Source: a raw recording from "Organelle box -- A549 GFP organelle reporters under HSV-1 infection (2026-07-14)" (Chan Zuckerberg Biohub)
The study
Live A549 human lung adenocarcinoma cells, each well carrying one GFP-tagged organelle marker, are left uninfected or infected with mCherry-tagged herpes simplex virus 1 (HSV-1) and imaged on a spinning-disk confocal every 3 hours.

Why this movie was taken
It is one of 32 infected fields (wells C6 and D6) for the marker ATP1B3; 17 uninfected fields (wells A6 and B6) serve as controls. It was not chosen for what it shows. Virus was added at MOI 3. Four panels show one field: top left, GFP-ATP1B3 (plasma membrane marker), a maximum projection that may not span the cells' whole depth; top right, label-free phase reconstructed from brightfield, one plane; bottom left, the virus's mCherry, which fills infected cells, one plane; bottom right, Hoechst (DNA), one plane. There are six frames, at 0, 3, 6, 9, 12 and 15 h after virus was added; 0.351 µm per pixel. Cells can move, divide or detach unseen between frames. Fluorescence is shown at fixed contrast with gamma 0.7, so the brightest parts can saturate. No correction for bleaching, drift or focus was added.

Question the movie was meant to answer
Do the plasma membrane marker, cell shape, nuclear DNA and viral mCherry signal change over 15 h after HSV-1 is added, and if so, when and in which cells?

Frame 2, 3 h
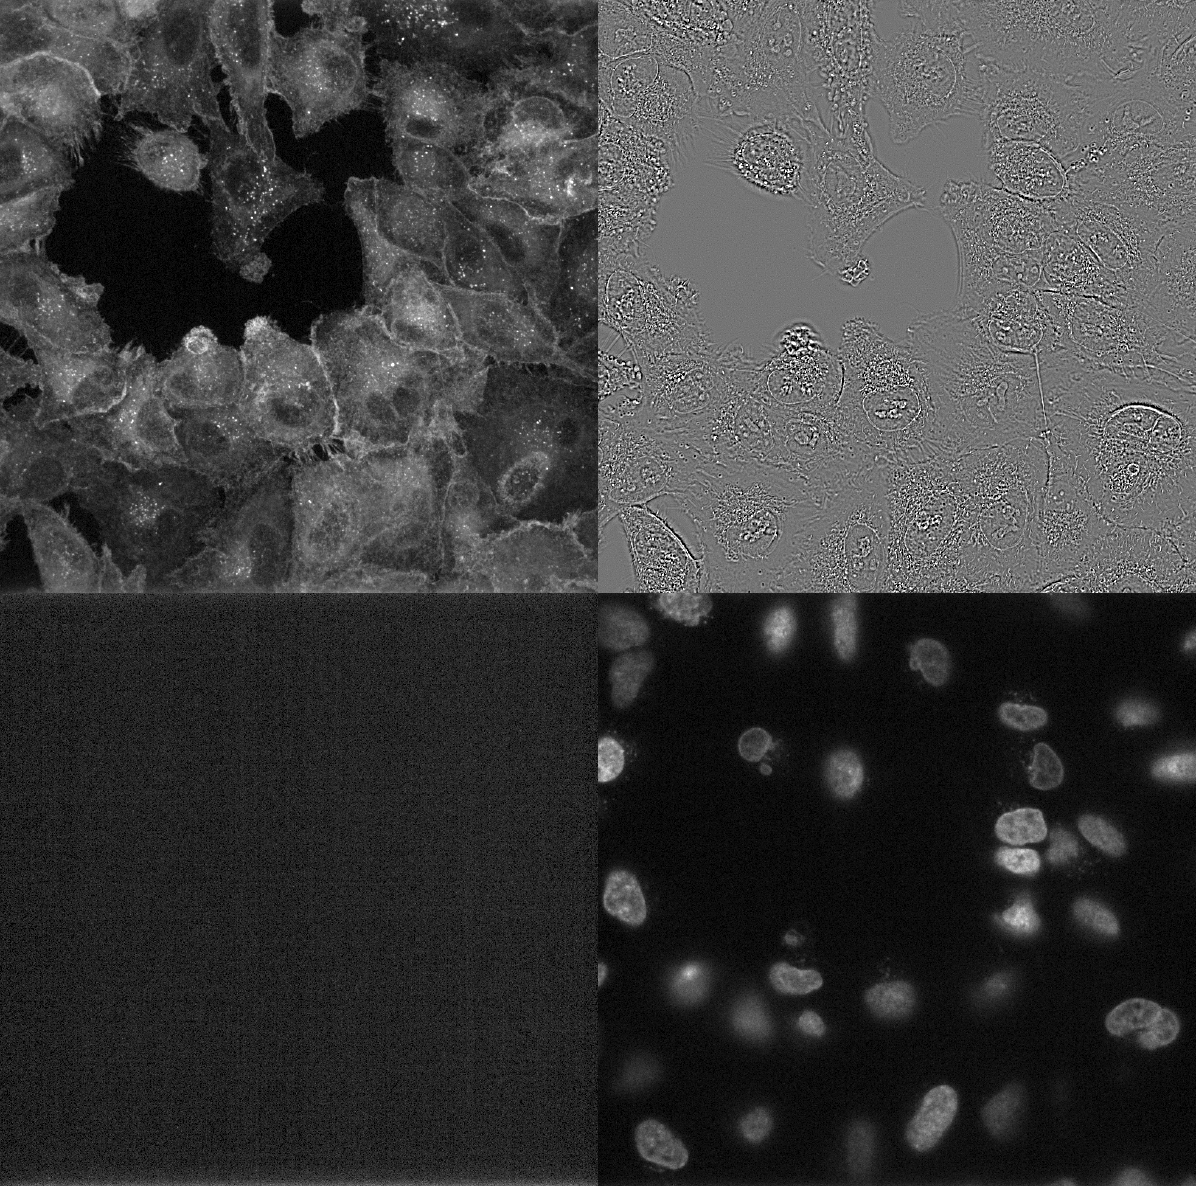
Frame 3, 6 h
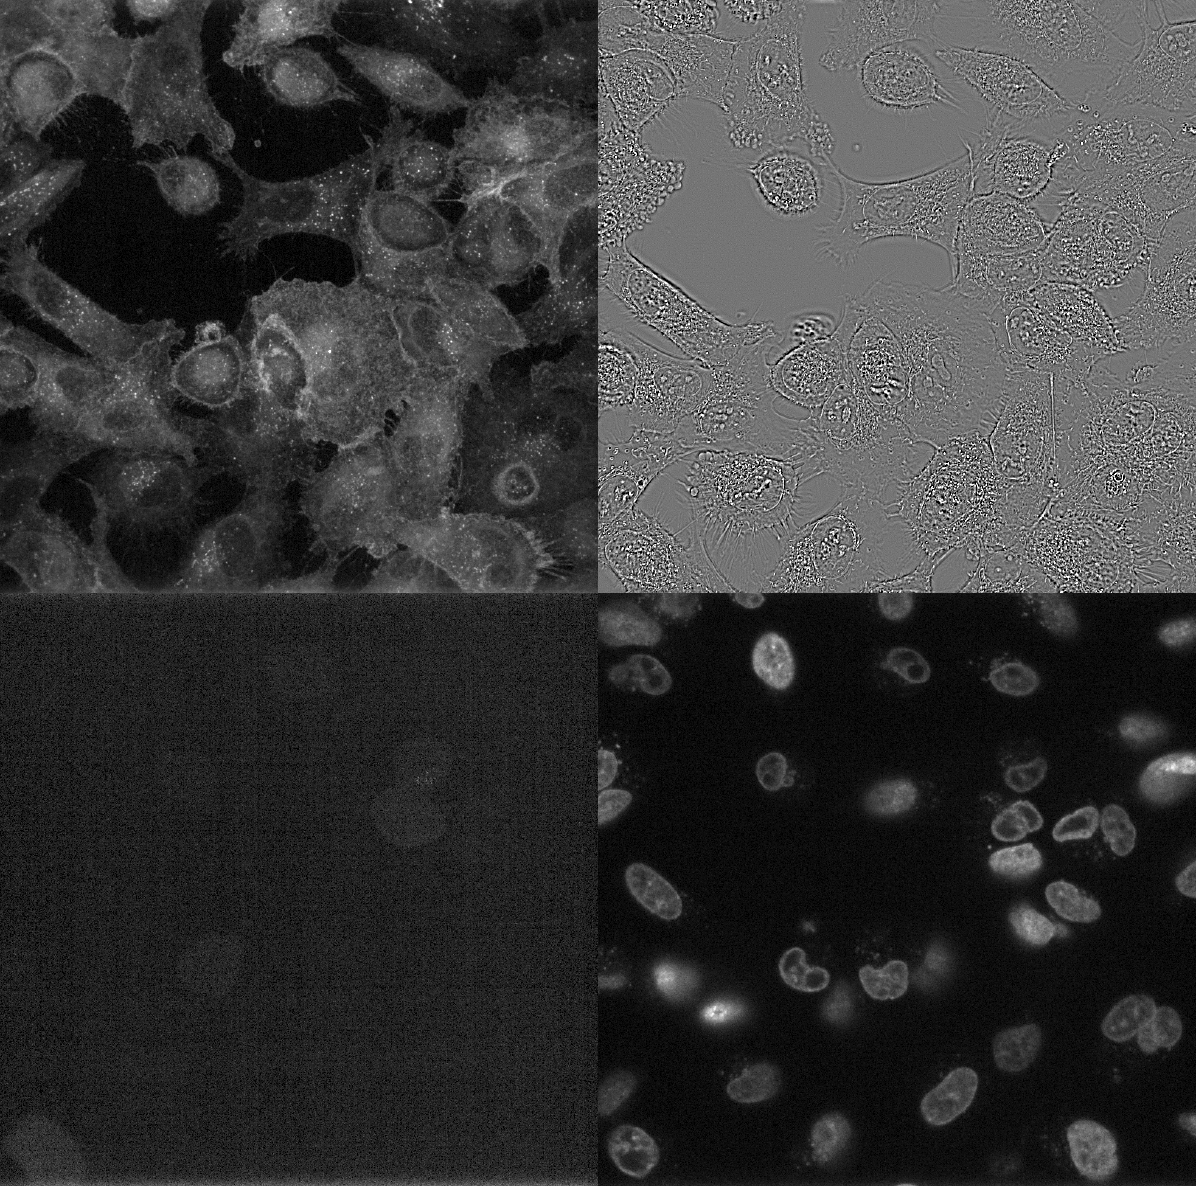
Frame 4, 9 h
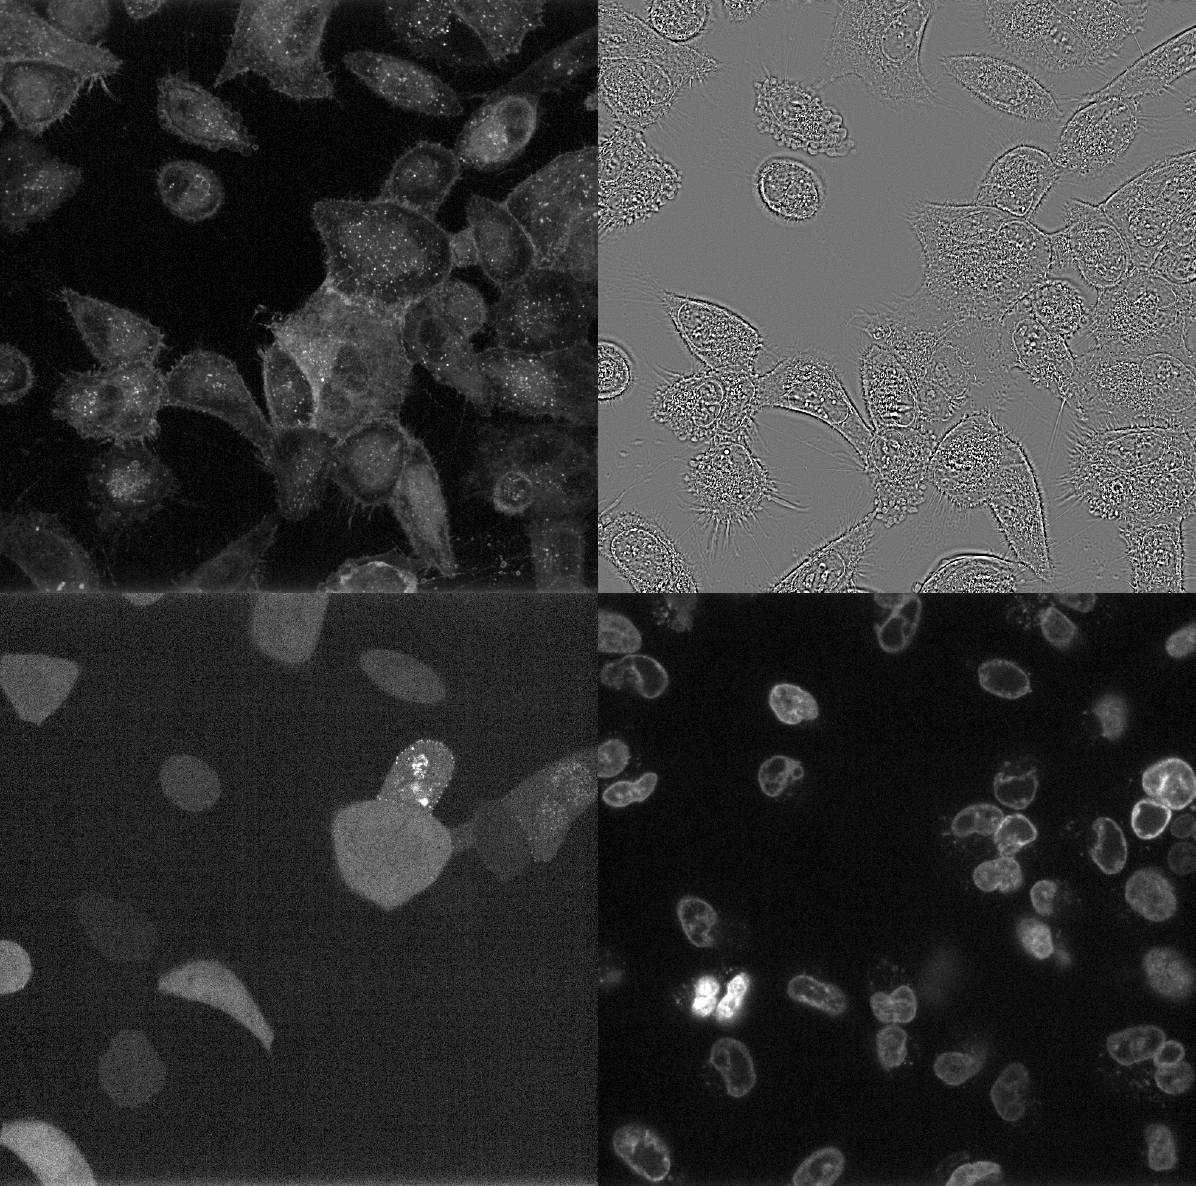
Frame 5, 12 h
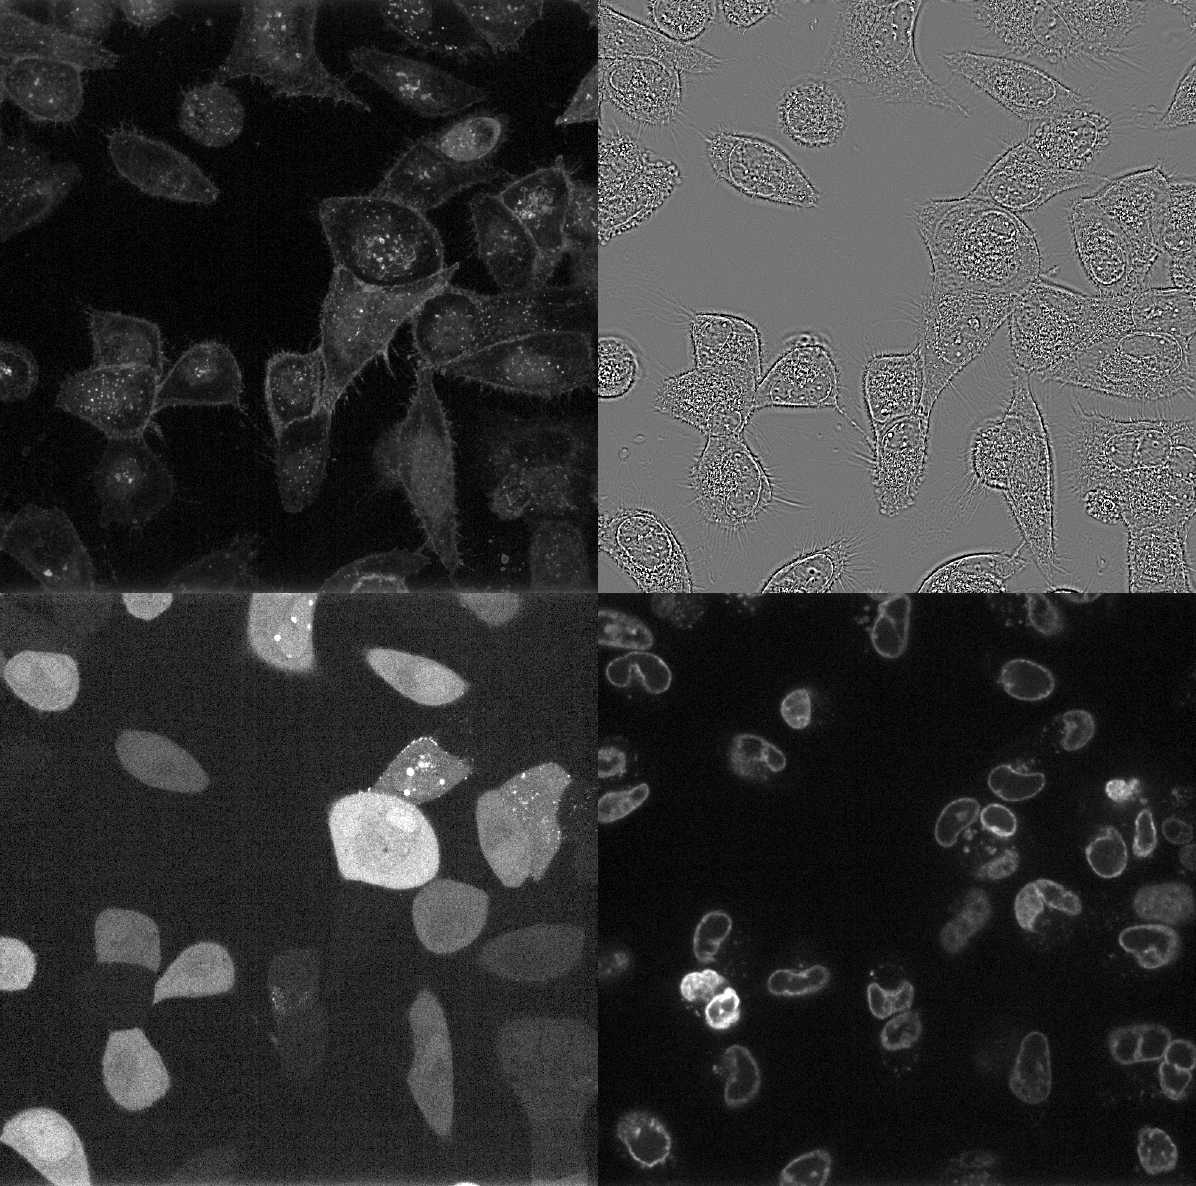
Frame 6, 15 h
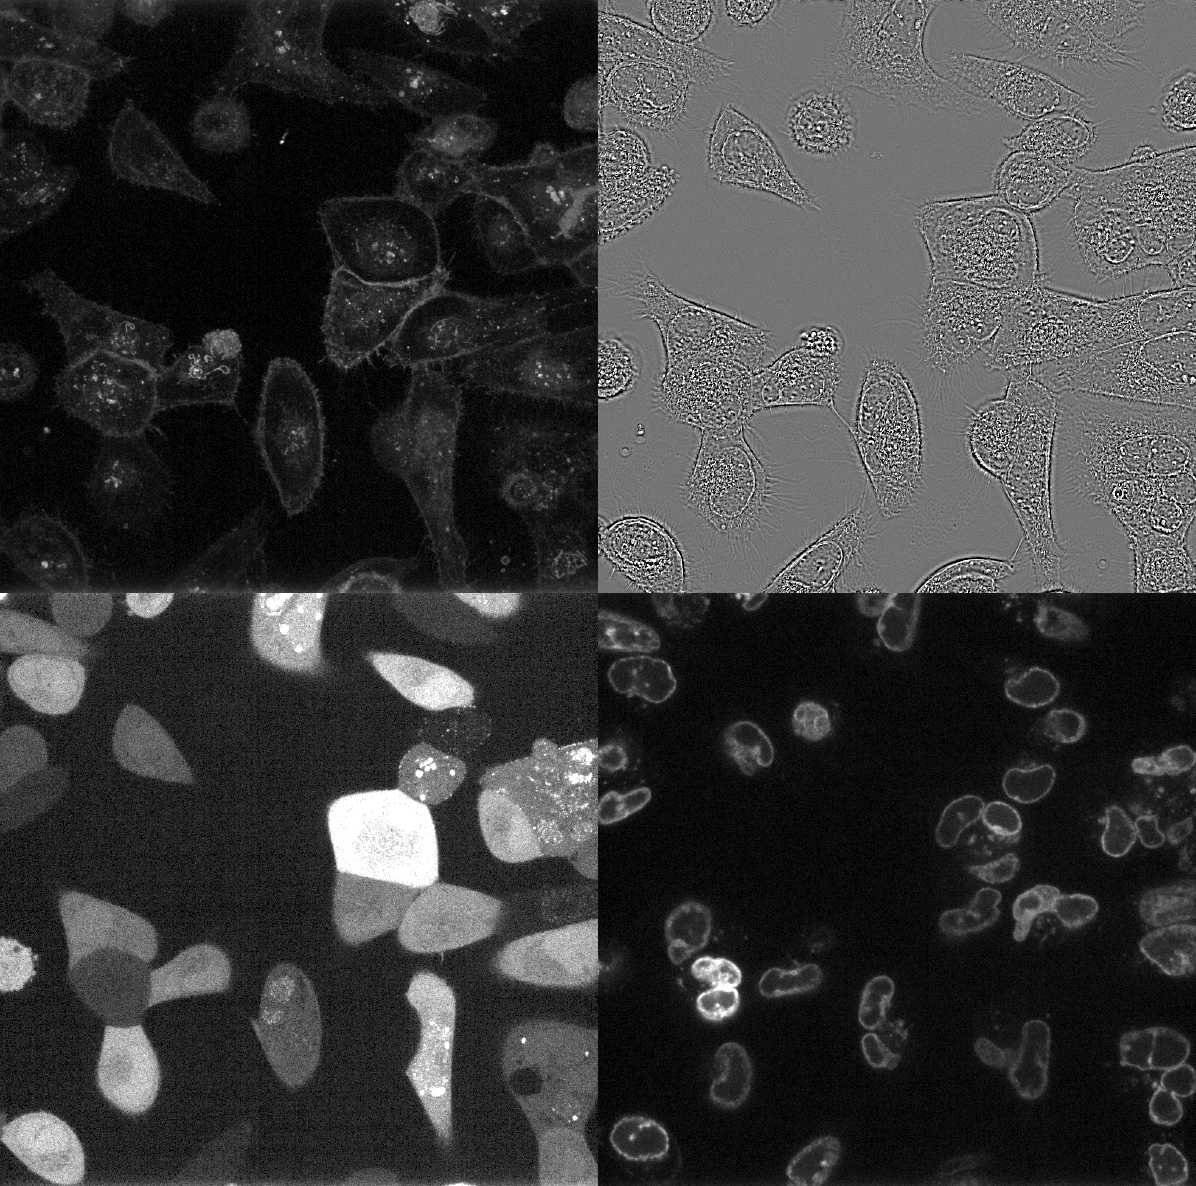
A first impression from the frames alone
ATP1B3 is lost from the cell surface before, and independently of, detectable viral mCherry, while perinuclear puncta last longer. Seen: the surface signal falls steadily from 3 h, when no cell shows mCherry, and fades in reporter-dark cells too. Puncta beside nuclei fade less and dominate by 12-15 h. The earlier notes report that uninfected fields keep nearly all their signal. Established: HSV-1 host shutoff starts early. Inference: stopped synthesis alone would remove the marker at its normal turnover rate. Losing most of it in 15 h suggests fast turnover, active internalisation, or an uninfected-looking population that is in fact infected below detection. Loss of a Na+/K+-ATPase subunit could also change ion balance, volume and adhesion, and so contribute to the cells separating.

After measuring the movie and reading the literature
Sodium-pump tag fades before the viral reporter appears
In three herpes-infected fields the glow of a tagged sodium-pump subunit inside lung cells fell to about a fifth in 15 hours, and in most cells that fall began before the virus's red reporter could be seen; whether those red-dark cells were already infected is likely but not proven.

The tests that would give a cause (cycloheximide, vhs-null virus, inhibitors, a second GFP marker) could not be run, so only the fade and its timing are established.

ATP1B3 is a beta subunit of the sodium pump. Its in-cell GFP falls to 0.16-0.23 of its start by 15 h in 3 of 3 infected fields and stays at 0.78-0.84 in 3 of 3 uninfected fields. Fields come from two wells per condition. Gaps were masked out, and controls on the same schedule make bleaching unlikely.

The fall comes mostly ahead of detectable mCherry. At 3 h, 82 of 82 nuclei are dark and GFP beside them is 0.80 of baseline against 0.95 in controls, a small difference; at 6 h, 71 of 74 are dark and the values are 0.61 and 0.86. At 9 h more than half of 50 dark cells are below the controls' 5th percentile. Of six tracks, four lost 45% or more while dark, one fell as it lit, and one kept its GFP until the frame before it lit. I viewed two; one is sound and one is an abnormal cell.

Before the reporter is not independent of infection, but hidden infection is not proven either. Dark nuclei are shifted, as a group, towards rim-placed DNA, yet only about 4 of 50 at 9 h and 6 of 22 at 12 h pass the cut, against 0 of 87 and 2 of 102 in controls. Most nuclei are lit by 15 h (41 of 56), and published single-cell reporters vary by hours (PMC10901367), so I favour infection below detection at about 60%. Lit cells have less GFP than dark ones at 9 h only.

The claim that surface goes while puncta stay is weakly right in direction and too strong in size. Puncta contrast keeps 0.57-0.74 and outline contrast 0.48-0.54 (raw line brightness 0.37-0.43), while the haze keeps 0.16-0.23; an evenly dimmed image would not look like this. Bright spots also become fewer, as they do in controls. The maximum projection cannot separate flat membrane from ER-Golgi haze, and rounding strengthens edges, so it could inflate outline survival; it cannot make the overall fall.

Early host shutoff with turnover of the existing pool is the simplest untested account; active internalisation and a general GFP effect remain open.

No paper comes with the record. Broad surface-protein loss in HSV-1 infection is published in bulk (PMC7539533), and shutoff-dependent loss of tetherin is too (PMC3838292). What is left as new is live timing for one tagged pump subunit: a new case of a known kind.

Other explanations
1) Active virus-driven internalisation or degradation. For: puncta slightly better kept than lines in 3 of 3 fields, late perinuclear clusters, one tracked cell. Against: fewer bright spots, no gain in their contrast, and outlines keep about half. About 25% as main driver; untested. 2) General loss of any GFP fusion rather than ATP1B3. Not testable here; about 40%, overlapping with shutoff. 3) Uninfected bystanders fading through a signal or the inoculum. For: most dark cells at 3-9 h lack clear marginalisation. Against: most nuclei are lit by 15 h. About 20%; no mock-inoculum or UV-virus test. 4) Bleaching, drift, focus. Same-schedule controls keep about 80%; uniform dimming fails. Exact exposure equality is not stated in the record. Under 5%. 5) Gaps or cell loss: in-cell values used; loss of brighter cells from the field could add a little. 6) Cell shape in the maximum projection: rounded cells have taller edges, so line contrast may overstate surviving surface density. Likely contributes to lines.

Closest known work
Nearest, PMC7539533 (opened): HSV-1 in HaCaT at 6 h, MOI 10; 121 annotated plasma-membrane proteins fall over 2-fold at the surface, only 9 in whole-cell lysate. Same: early broad surface loss. Differs: bulk proteomics; the searched text names no ATP1B or ATP1A, but Tables S6/S7 were not readable and may list ATP1B3. Left as new: live per-cell timing of an ATP1B3 tag against a viral reporter. PMC3838292 (opened): tetherin virtually undetectable at 18 h, vhs needed; different protein, fixed cells. PMC13644772 (opened): pUL56 removes neuronal channels; no ATP1 hit. PMC10901367 (opened): reporter onset varies over hours in single cells; no membrane marker. PMC8262985 (opened): HSV-1 envelopment uses recycling endocytic membranes. PMC11242325 (opened): no beta-subunit half-life in passages found. Abstract only: PMC6070287 and PMC7925104 (shutoff), PMC5378911 (chromatin marginalisation).

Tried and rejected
First rim index (mask too wide) missed plain ring nuclei; replaced by a radial-peak index, which fails for a few nuclei. Tracking gave only 6 cells from 0 h; only 2 viewed. mCherry-GFP correlation rejected: it is negative in controls and at 0 h. Puncta count rejected as a persistence measure because it falls in controls. Field means rejected because gaps open. Uniform dimming rejected. Three Na,K-ATPase searches found no ATP1B3 study in HSV-1, weak evidence of absence. Corrected from my first draft: the 3 h field ratios do not overlap controls but are close; outlines do not survive quite as well as puncta; 'many dark cells look infected' was too strong.

